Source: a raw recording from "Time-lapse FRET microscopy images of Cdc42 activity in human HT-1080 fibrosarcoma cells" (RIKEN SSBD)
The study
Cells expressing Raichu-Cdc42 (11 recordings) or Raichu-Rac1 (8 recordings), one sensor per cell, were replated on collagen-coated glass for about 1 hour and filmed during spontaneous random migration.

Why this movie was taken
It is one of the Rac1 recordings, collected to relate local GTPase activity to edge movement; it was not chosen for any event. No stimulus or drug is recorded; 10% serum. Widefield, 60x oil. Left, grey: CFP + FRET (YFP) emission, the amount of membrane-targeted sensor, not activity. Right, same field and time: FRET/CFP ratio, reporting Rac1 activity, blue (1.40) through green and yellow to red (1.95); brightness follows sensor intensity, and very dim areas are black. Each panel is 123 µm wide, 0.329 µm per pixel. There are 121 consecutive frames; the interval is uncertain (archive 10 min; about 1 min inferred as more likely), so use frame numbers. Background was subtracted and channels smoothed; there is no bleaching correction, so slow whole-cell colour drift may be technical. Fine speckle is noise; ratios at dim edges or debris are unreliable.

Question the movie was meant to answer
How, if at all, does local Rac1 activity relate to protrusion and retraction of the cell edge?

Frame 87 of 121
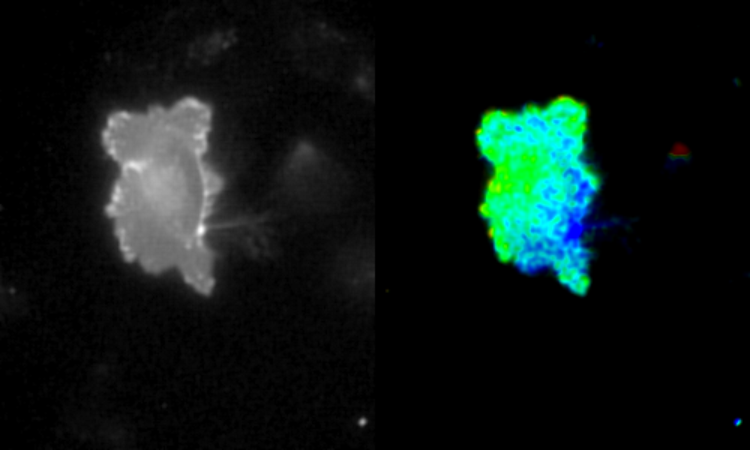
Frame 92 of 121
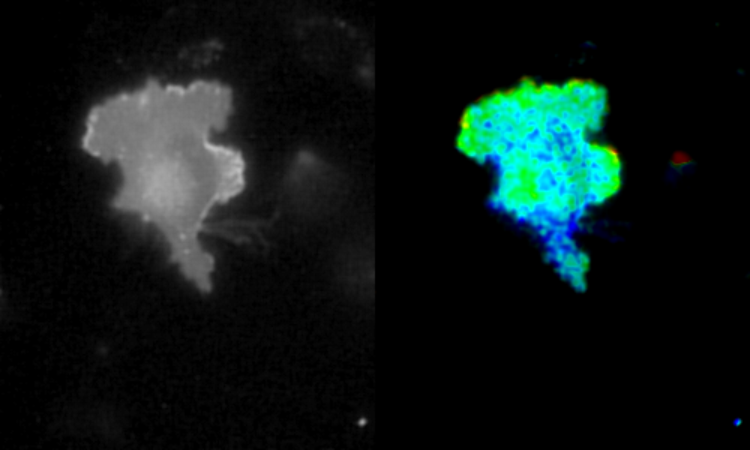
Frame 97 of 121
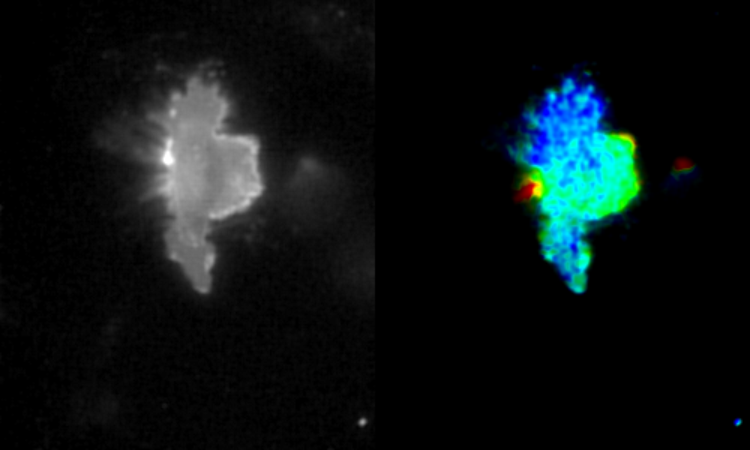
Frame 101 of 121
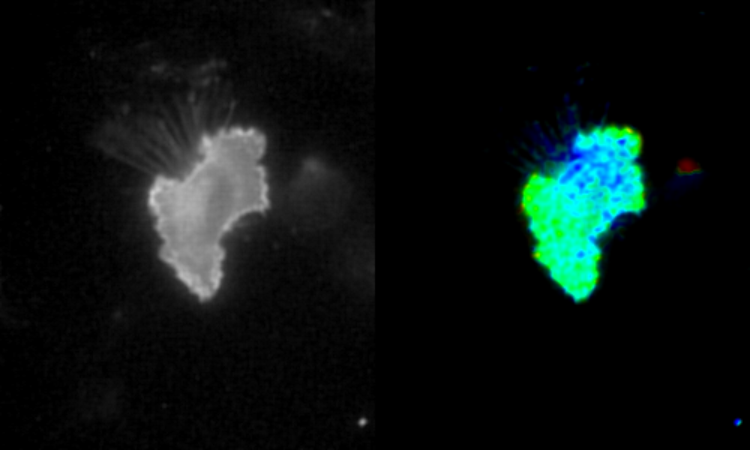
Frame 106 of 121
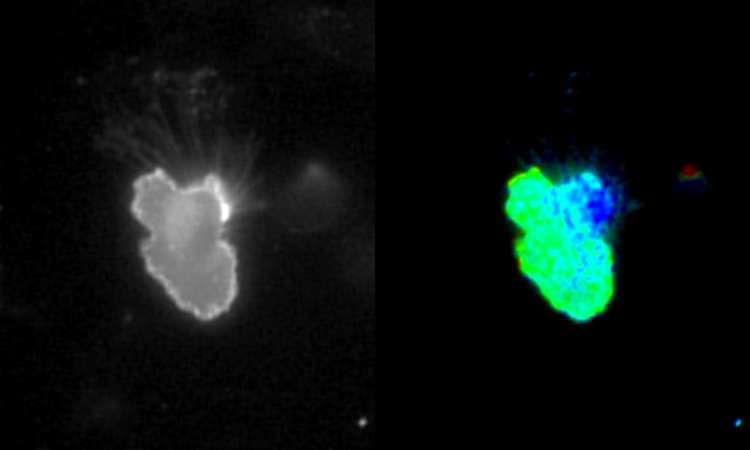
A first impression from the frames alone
An anchored low-Rac1 tail is rescued and becomes a front without recoiling. Seen: the tail base and much of its length are low at frames 90-97 while its tip stays almost fixed. It then regains activity (97-100), widens and advances by 103-106. This breaks the usual order here of Rac1 loss, ragged margin and recoil, and differs from the tail at 51-53, which recoiled before recovery. Its tip stayed modestly active. Inference: low Rac1 may permit retraction without being sufficient; surviving adhesions, residual tip activity or release of the opposite upper front may allow rescue. A recovering quiet lobe is a useful natural control.

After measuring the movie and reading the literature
A quiet cell tail holds, then leads
In one crawling cancer cell, one of seven lobes that lost Rac1 signal narrowed but kept its tip almost in place, then regained the signal and widened into the new front, while the other six lobes pulled back far.

One of seven low-Rac1 lobes in this cell held its tip and later became the front. The cause was not tested, the other three movies opened gave no clear second case, and the claim that the tail did not recoil is only half right.

The tail began as a broad lower lobe. As its Rac1 signal fell, from about frame 85, its flanks withdrew; by frame 93 the region had lost 55% of its area, most rapidly when the signal was near its lowest (50-59% across mask thresholds). What remained was a narrow axial stub. Its tip drew back just 2.3 um, while the other six quiet lobes drew back 16.8-21.9 um. From frame 99 the tip moved on, and the stub widened from 40 to at least 80 px by frame 103. So quiet and shrinking went together as usual, but the tip was spared.

The low signal is not explained by dimness. At frames 90-91 the tail lay at the 7th-9th percentile of pixels of similar brightness and edge distance, on a stable stage. Brightness did rise during recovery, so part of the later rise may be technical.

When did it recover? The lower region as a whole brightened in ratio by frame 94, but losing low flanks can raise its median. In a fixed shaft zone the rise is clear by frame 96 and mostly occurs at 97-99. The upper front lost signal from about frame 93 and area at 95-98. The two ends thus switched together, within the resolution here. I cannot say which led, and release of the upper front remains a live explanation beside adhesion at the tip.

Does low Rac1 permit retraction without being sufficient? The depth of the loss did not separate fates, and many low edge pixels survive six frames in all four cells (40-68%). In one cell, however, highly active edges were lost as often, and the tail's own coverage was ordinary until about frame 90. Ratio tracks area change in this region over the whole movie (p about 0.01), but not securely within the episode (p 0.11). My automatic rule missed this very tail, so its counts cannot say how rare rescue is.

The nearest paper opened, PMC2573959, already describes local retraction before large lamellipodia in the same cells with the same sensor; the likely source reports retraction preceding inactivation and protrusion paired with retraction elsewhere. What is left is a good single example and a test: image an adhesion marker with Rac1 and ask whether held tips restart.

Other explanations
1. Thickness/intensity or ratio artefact: against, matched pixels and whole-movie rank correlation of ratio with intensity 0.07. For: tail intensity rises 0.31 to 0.45 with the ratio, and brighter edge pixels read up to about 0.04 higher, so part of the recovery could be technical. Raw channels were not available. About 0.1 for most of the effect.
2. Adhesion-held tip: for, 2.3 um recoil with collapsing flanks; against, other lobes also leave tethers (retraction fibres) yet recoil 17-22 um; no adhesion marker. About 0.45; untested.
3. Shutdown or collapse of the upper front releases the tail: for, upper ratio falls by f93 (1.592 at f91 to 1.552, intervals separate) and shaft recovery is mostly f97-99, together with the area collapse f95-98. Against: lower-region ratio and growth turned up at f92-94, before upper area fell, but this is exposed to the flank-loss bias. About 0.35. My earlier view that collapse could not be the trigger is not secure.
4. Residual tip activity protects the tail: tip-shaft intervals mostly overlap. About 0.1.
5. Independent fluctuation of lobes: n=1, cannot be excluded. About 0.25. Rivals 2-5 overlap.

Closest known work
PMC2573959 (opened in passages) is nearest: HT1080, Raichu-Rac1, 1-min imaging; formation of large lamellipodia was preceded by local retraction, with a suggested tension-dependent response. Same: local retraction then extension. Differs: no low-Rac1 lobe with a held tip in the passages read.
PMC4669460 (opened in passages): retraction precedes inactivation; population maps, not fates of single lobes.
PMC8942371 (opened in passages): Rac1-GTP rises during retraction, peaks at maximum retraction speed, and restrains retraction; its signal is sampled 1-2 um from the edge over tens of seconds. Here the lobe ratio is near its minimum at greatest area loss.
PMC7380942 (opened in passages): low Rac1/high RhoA rear retracts when a GTPase wave arrives; ROCK inhibition prevents tail retraction. No rescue to a front read.
PMC3914813, PMC6863396: seen only as search openings.
Left as new: one worked example of a low-Rac1 lobe whose tip held and later led.

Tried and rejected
Stage drift: rejected. Dimness or edge distance as the source of the low ratio: rejected by matching. Display and processing: values are decoded from 8-bit colour of smoothed, fixed-range ratios with no bleaching correction; a tail falling and recovering within about 15 frames relative to its own cell is not slow drift, and the tip and width changes are in the grey channel too. Projection and time averaging are not involved (single-plane widefield as described); out-of-focus height cannot be excluded. Mask threshold: loss 50-59%.
Not upheld: 'breaks the usual order' for the lobe as a whole; a causal lag (lag curve flat, 0.69-0.71 with area leading by 1-5 frames; episode-only shift test p 0.11). My first draft used fractional area loss as the contrast, but fixed-region losses in other lobes (e.g. about half in the f38-46 region) overlap the tail's 55%, because those regions include cell body. Tip recoil is the measure that separates. Seven lobes were hand-listed after seeing the movie, and the last is still moving at the end.
Not run: adhesion or myosin imaging, raw CFP/FRET channels, the four unopened Rac1 recordings.

